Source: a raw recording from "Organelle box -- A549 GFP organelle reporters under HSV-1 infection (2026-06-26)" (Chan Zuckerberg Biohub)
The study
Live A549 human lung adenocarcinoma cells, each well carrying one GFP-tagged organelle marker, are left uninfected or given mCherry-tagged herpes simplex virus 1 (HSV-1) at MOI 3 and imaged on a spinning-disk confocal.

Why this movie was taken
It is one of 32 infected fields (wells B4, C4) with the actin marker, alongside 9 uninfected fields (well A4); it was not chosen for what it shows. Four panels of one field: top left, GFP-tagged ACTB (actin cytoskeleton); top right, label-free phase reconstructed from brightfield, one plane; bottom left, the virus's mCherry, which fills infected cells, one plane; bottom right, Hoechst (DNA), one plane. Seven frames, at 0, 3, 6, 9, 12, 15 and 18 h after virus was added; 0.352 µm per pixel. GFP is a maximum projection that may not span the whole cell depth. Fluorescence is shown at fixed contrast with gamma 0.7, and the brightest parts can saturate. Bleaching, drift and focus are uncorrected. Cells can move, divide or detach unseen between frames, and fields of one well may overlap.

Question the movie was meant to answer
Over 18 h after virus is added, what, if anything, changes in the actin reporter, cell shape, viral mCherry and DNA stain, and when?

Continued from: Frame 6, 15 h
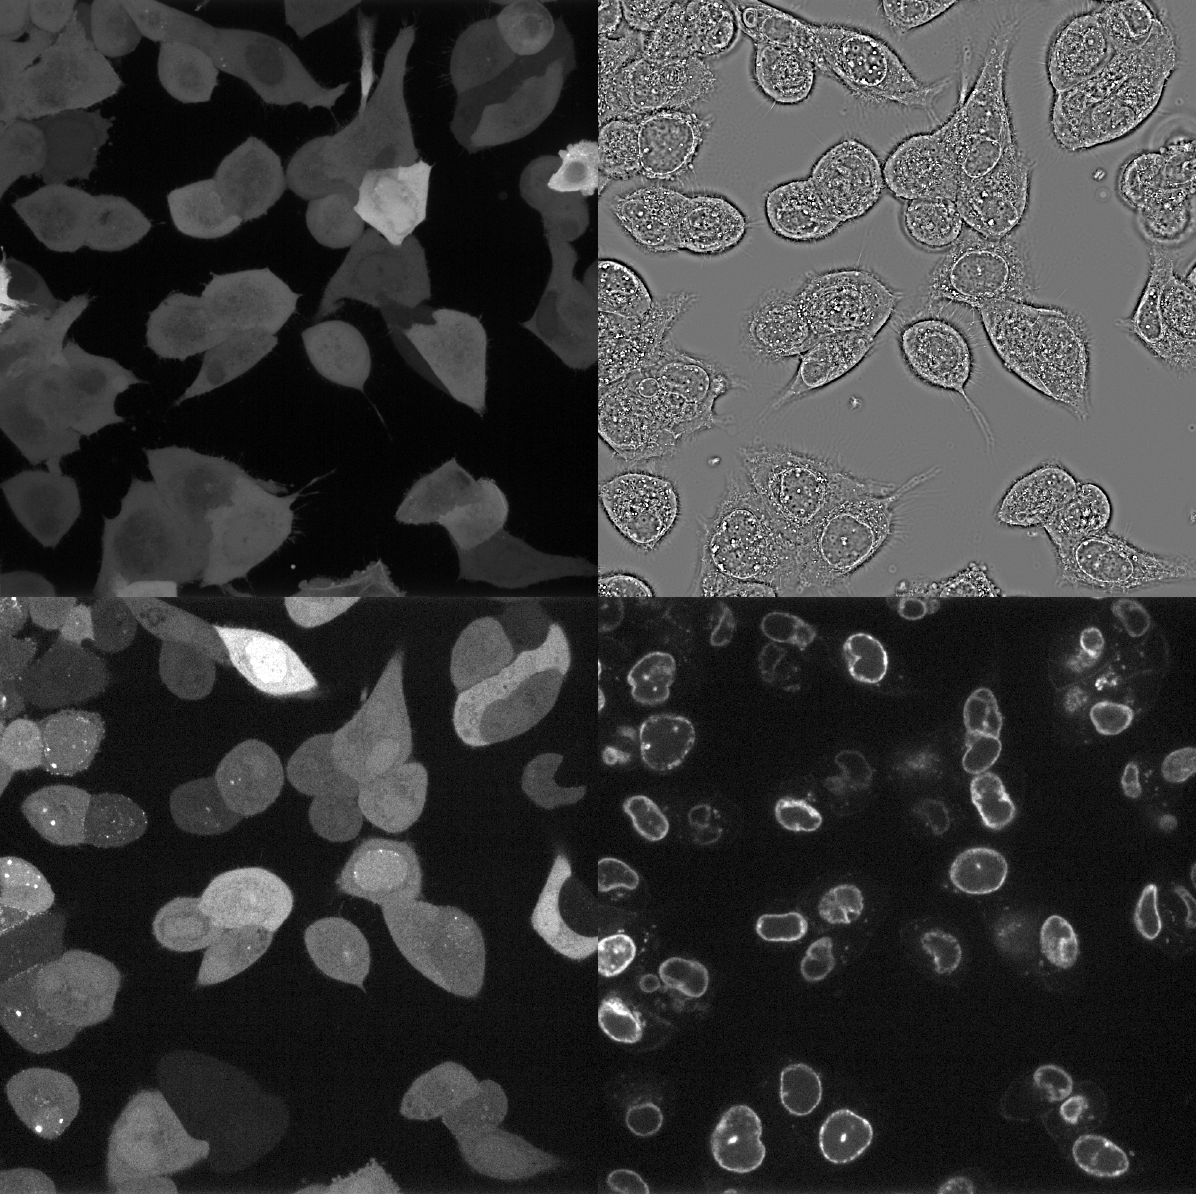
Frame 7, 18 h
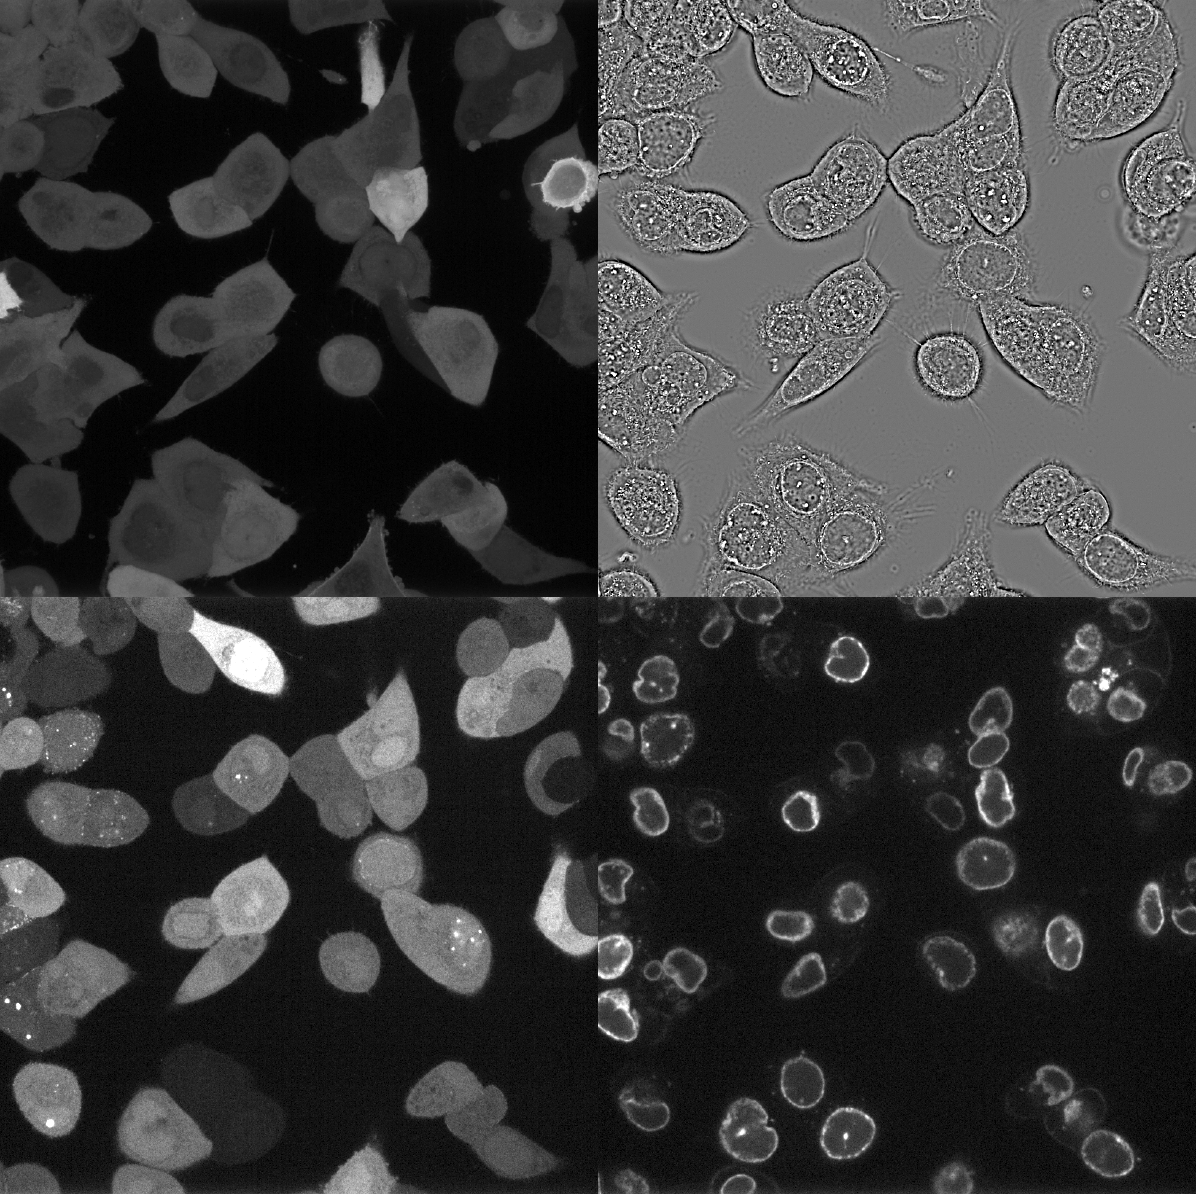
Late infection continues without general collapse: most infected cells stay attached, and mCherry still rises but more slowly, the field average gaining about half as much as in the previous interval. The former bleb-fringed ball, now a polygon, has brightened further and gained mCherry puncta over its rimmed nucleus, perhaps viral assemblies.

Adhesion still fails cell by cell. The central oval has lost its tail and become a ball with fine retraction fibres, while a nearby cell has lengthened into a spindle. The brightest spindle has pulled in its tip, leaving a small tethered fragment. The ACTB-bright cell's old tail is now a broad, thin patch with no visible link to its body, possibly severed and re-spread.

Two adjoining cells at the left now have closer mCherry levels. The dimmer one has nearly doubled, to about four-fifths of its neighbour, which also rose, so catching up explains this better than fusion. Two lower-edge cells have rimmed nuclei but almost no mCherry, so weak reporter does not prove absence of infection.

ACTB-GFP shows no general stress-fibre response. The lower-edge cell has extended a point with bundles along its sides. A strong expresser has rounded; its bright ring is mostly cytoplasm around the nuclear shadow, no brighter than at 15 h.

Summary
HSV-1 normally expresses genes and replicates in the nucleus, while actin and adhesions hold the host cell's shape. At 0 h most cells are flat, with textured nuclei and no mCherry. By 3 h many contract, bleb and lose contacts, and by 6 h several are spheres with retraction fibres; cell cover falls from 77% to 60% and then 44%. mCherry is barely detectable in one cell at 3 h, in about fifteen at 6 h and in most by 9 h, then climbs at uneven rates and slows after 15 h.

Host chromatin moves into rims and partitions around Hoechst-poor spaces, probably replication compartments. This starts by 3 h in the first mCherry-positive cell and is common from 6 h. By 15-18 h most nuclei look rimmed, and some have enlarged by about half.

Shape does not track viral expression. From 9 h infected cells re-spread, rejoin neighbours or shift their bodies, so some adhesion and contractility must persist, but cover recovers only to about 50%. Others contract late, including a central cell that becomes a tailed oval at 15 h and a ball at 18 h. Most cells remain attached at 18 h.

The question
The movie answers most of this. The order is clear: contraction by 3 h, mCherry and chromatin rims widespread enough to see from 6 h, then mixed re-spreading and rounding from 9 to 18 h. Comparing 0, 6, 9 and 18 h shows it best. Two other infected fields, one in another well, follow the same course. Three uninfected fields show no mCherry or rims, and their cells spread from 41% cover to about 80-90%.

ACTB-GFP changes mainly with cell outline, with no general stress-fibre response. Its nuclear shadow fades, from a median 0.57 of cytoplasmic signal to about 0.9 at 6 h and 0.83 at 18 h, while uninfected cells stay near 0.5-0.65. The shadow partly returns in some re-spread cells, so thickness probably explains much of this. One lower-edge cell gains marginal bundles at 15-18 h. Cell signal falls by about a quarter, against 11-17% in two uninfected fields, so bleaching may explain part. A reporter this diffuse could also miss filament changes.

Rimmed chromatin with rising mCherry strongly suggests infection. The controls tie the early contraction to the infected wells, but they started sparser, come from one well and cannot separate virus from other inoculum components. Three-hour gaps limit timing.

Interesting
1. Many cells contract before clear mCherry, then some re-spread while expressing it. In fibroblasts, rounding and blebbing instead come with late gene expression (PMC7948757). Entry or immediate-early signalling might loosen adhesions temporarily. I am confident of the sequence and of its absence in uninfected fields, not of the cause. Compare mock and UV-inactivated virus at five-minute intervals, with an adhesion marker.

2. Two touching lower-edge cells have rimmed nuclei from 6 h, yet stay almost without mCherry at 18 h. One was among the brighter cells at 6 h and then barely rose, while its initially fainter neighbour became about six times brighter. Infection may stall after chromatin reorganises, or some genomes may lack a working reporter; published abortive infections stop before replication compartments form (PMC6570482), so they fit poorly. The mismatch is clear; its cause is open. Stain for ICP4, ICP8 and a late protein, and label viral DNA.

3. Touching infected cells can converge in mCherry without fusing. The triangular cell and its neighbour reach similar mCherry at 15 h while ACTB-GFP still differs fourfold across their border. A left-hand pair also converges by 18 h, with the dimmer cell rising and the brighter not diluted. Catching up is therefore likelier than fusion, though the left pair's similar ACTB-GFP cannot exclude it. Use membrane z-stacks and a photoactivated cytoplasmic dye.

